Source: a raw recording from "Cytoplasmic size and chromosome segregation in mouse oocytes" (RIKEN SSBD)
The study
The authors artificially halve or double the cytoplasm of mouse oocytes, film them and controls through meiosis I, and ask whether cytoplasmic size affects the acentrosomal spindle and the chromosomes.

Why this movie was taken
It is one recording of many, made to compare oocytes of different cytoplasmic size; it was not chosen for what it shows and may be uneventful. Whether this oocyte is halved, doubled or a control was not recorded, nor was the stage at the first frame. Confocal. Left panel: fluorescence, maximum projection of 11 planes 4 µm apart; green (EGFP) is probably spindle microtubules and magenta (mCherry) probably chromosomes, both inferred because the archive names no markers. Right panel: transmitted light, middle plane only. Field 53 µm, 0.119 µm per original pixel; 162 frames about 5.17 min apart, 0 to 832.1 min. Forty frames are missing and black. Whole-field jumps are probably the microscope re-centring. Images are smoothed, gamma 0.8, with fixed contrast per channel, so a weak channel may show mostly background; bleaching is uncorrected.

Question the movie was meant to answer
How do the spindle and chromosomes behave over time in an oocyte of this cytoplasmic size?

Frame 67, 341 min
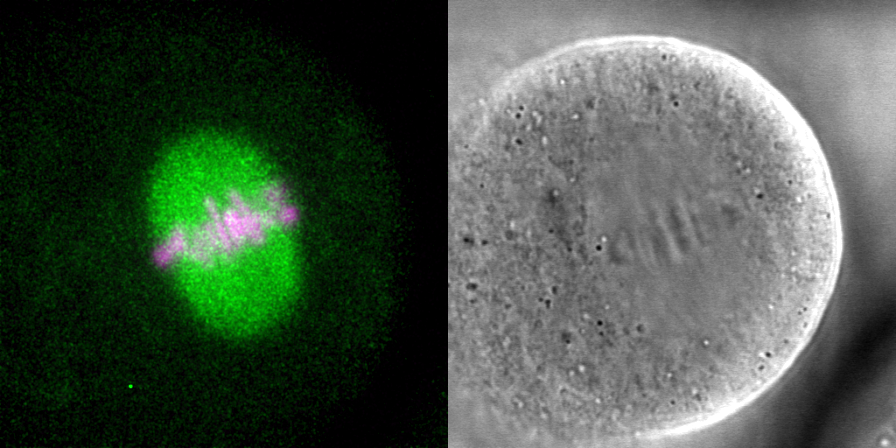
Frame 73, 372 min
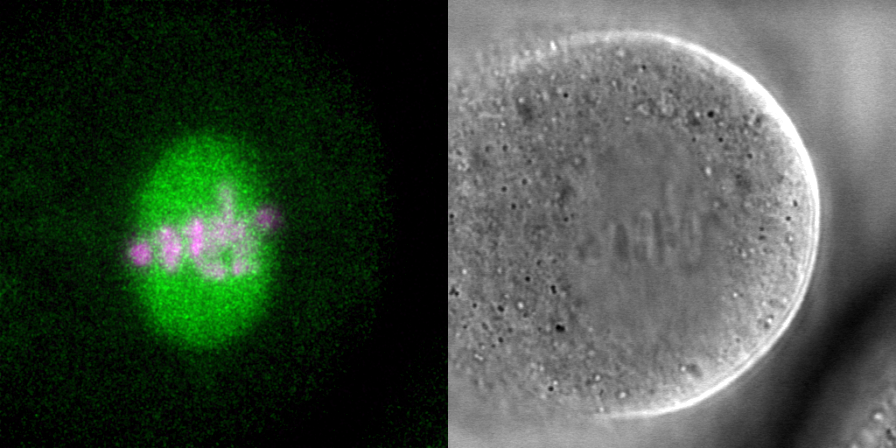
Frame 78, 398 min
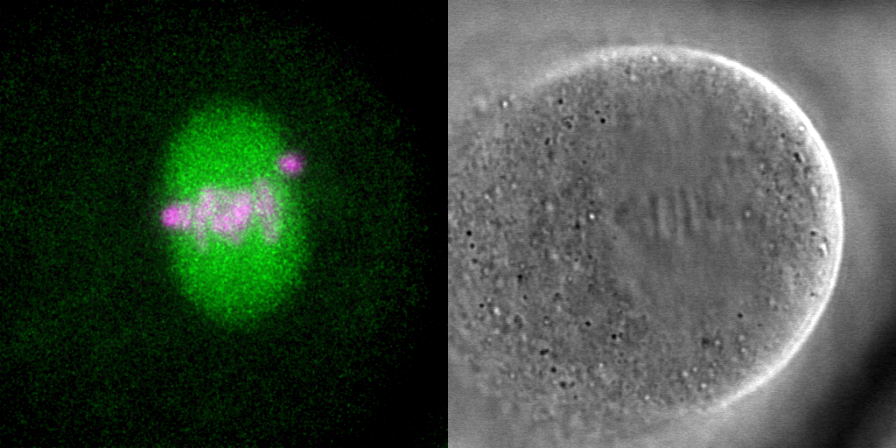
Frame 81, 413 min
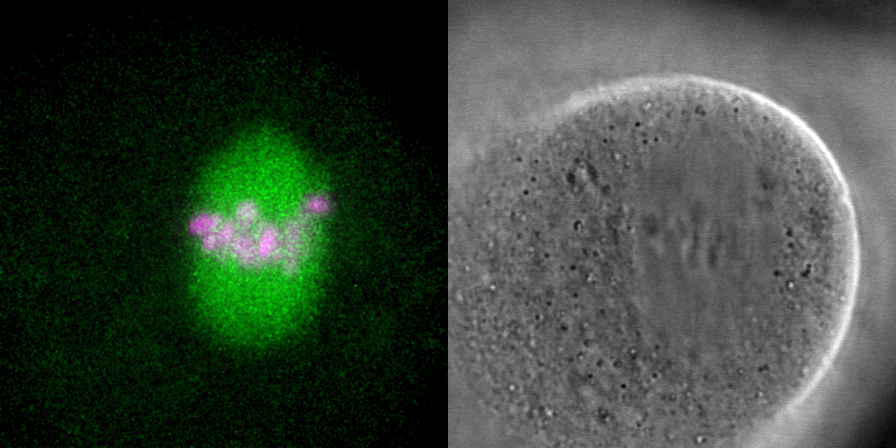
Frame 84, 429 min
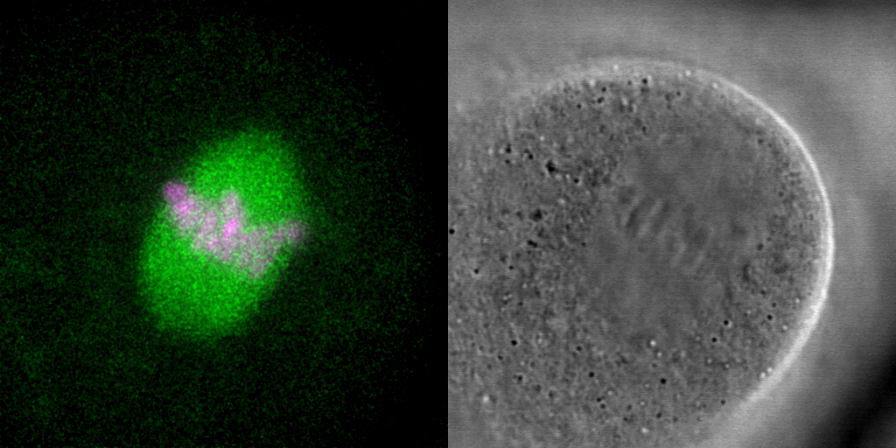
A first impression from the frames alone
One bivalent seems to stay compact outside the spindle for hours, then becomes a rod late. From about 341-357 min to 662 min a compact, round body repeatedly sits at the same flank, partly outside the microtubule array, while inner bivalents form axis-parallel rods. It stays near the equator, so it looks aligned, but it does not look stretched. From 713 min, and clearly at 734-832 min, that flank instead carries an elongated rod. If this is one bivalent, it may have gained full bipolar tension only around 11 h after envelope breakdown. A late, weakly attached kinetochore could help explain the metaphase delay even though the plate looks good. A small bivalent, or one with an unusual chiasma position, could also look round.

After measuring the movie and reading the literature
Outer chromosomes leave the spindle's edge late
In one mouse egg cell a compact chromosome body sat just outside one side of the spindle for about six hours and was then replaced by a rod inside it, probably because an outer chromosome pair was stretched late, although a turn of the spindle could give part of the same picture.

What cannot be tested comes first. Deciding that one bivalent gained bipolar tension needs its identity in z and its kinetochores; this copy has only maximum projections of planes 4 um apart, with 40 of 162 frames missing. A test for a roll of the spindle could be run and was not decisive.

In mouse oocytes, paired homologues (bivalents) start on the spindle surface as compact bodies and become rods along the spindle axis when pulled to both poles. In this oocyte one flank carried a compact body outside the microtubules in 56 of 57 readable frames from 341 to 718 min and in 2 of 20 later frames. Its length along the axis was about 2 um before and 4.4 um after. The change falls at about 703-729 min, some 11-11.7 h after envelope breakdown, over consecutive frames. So the observation is right for one flank of one cell.

The best reading is late stretching of an outer bivalent. The same flank position is then held by a rod inside the array, and the plate shows no abrupt rearrangement: similarity between neighbouring frames is 0.77-0.90 against a movie median of 0.80. Against it, the opposite flank lengthens at the same moment, from 3.7 to 6.2 um. A slow roll of the spindle would do that, and so would two outer bivalents stretching together. The green edge also moved outward by about 0.6 um, and the shape ratio is raised in some earlier frames too. Projection could therefore produce part of the apparent rod, but hardly six hours of protrusion followed by its absence. I put late stretching at 0.6 and a roll at 0.3. That it was the same bivalent for six hours is unlikely to be shown: the plate reorganised around 491-517 min, and the body merges with neighbours at about 548-650 min.

The suggested link to the metaphase delay is not supported. Both oocytes that divided, L44 and L4, did so with compact bodies outside their flanks, in 37 of 40 flank-frames just before anaphase. This oocyte was still in metaphase about 105 min after the change. L18 kept an outside body on one flank and showed no clear conversion. Their cytoplasmic sizes are unknown.

The kind of event is known. The nearest paper opened, PMC12457643, states that outer-equator chromosomes stretch later than inner ones and fail selectively when KIF11 is reduced. The source abstract reports that cytoplasmic size alters biorientation efficiency; its full paper was unavailable. What is left as new is one possible, very late case.

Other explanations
1. Slow roll of the spindle about its own axis, bringing already stretched bivalents to both profiles at 720-729 min. For: both flanks change together. Against: high frame-to-frame similarity (0.77-0.90), elongation of the flank object in consecutive frames, and no lasting return of an outside body in 20 later frames. A pure roll also needs the outside body to hide in front of or behind the spindle. 0.3.
2. Exchange of bivalents at the flank earlier. For: plate similarity is lowest at f71 (0.48) and f96-100 (0.53-0.63), when the plate reorganised, and the body is merged at about 548-650 min. Likely, about 0.6; compatible with the best reading of the last event.
3. Rod along the line of sight: spindle axis lies in the image plane, so an axial rod should look long. 0.04.
4. Always-round small bivalent: would not be replaced by a rod without a roll. 0.05.
5. Threshold, bleaching or array widening alone: threshold-robust, minor axis steady, but the green edge moves 0.6 um. 0.03.

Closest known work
PMC12457643 (opened), Mishina et al. 2025, same laboratory. Same: chromosomes remaining in the outer equator stretch later than inner ones (citing Takenouchi 2024, not found open, not read); in Kif11-haploinsufficient oocytes outer bivalents fail to stretch, with delayed or blocked anaphase. Different: population data and a genetic defect; controls were fully stretched by metaphase. What is left as new: one possible case of stretching as late as about 11-11.7 h.
PMC3898714 (opened in passages): weak checkpoint response to a few misaligned or achiasmate chromosomes.
PMC3220673 (abstract only): a single bivalent efficiently inhibits cyclin B1 degradation; opposite emphasis.

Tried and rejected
Threshold choice and spindle widening as sole causes: rejected. Abrupt roll at 703-744 min: not seen in plate similarity, but a slow roll is not excluded. Transmitted-light rods at the flank: too noisy to follow the body. Radial lying of the bivalent before the switch: ratio stays above 1, not supported, though the strip clips radial length. Late conversion in sister movies: none clear; the measure does find protruding bodies there. Cannot be run: kinetochore distance, z-position and identity through 548-650 min, since the archive copy has only maximum projections.

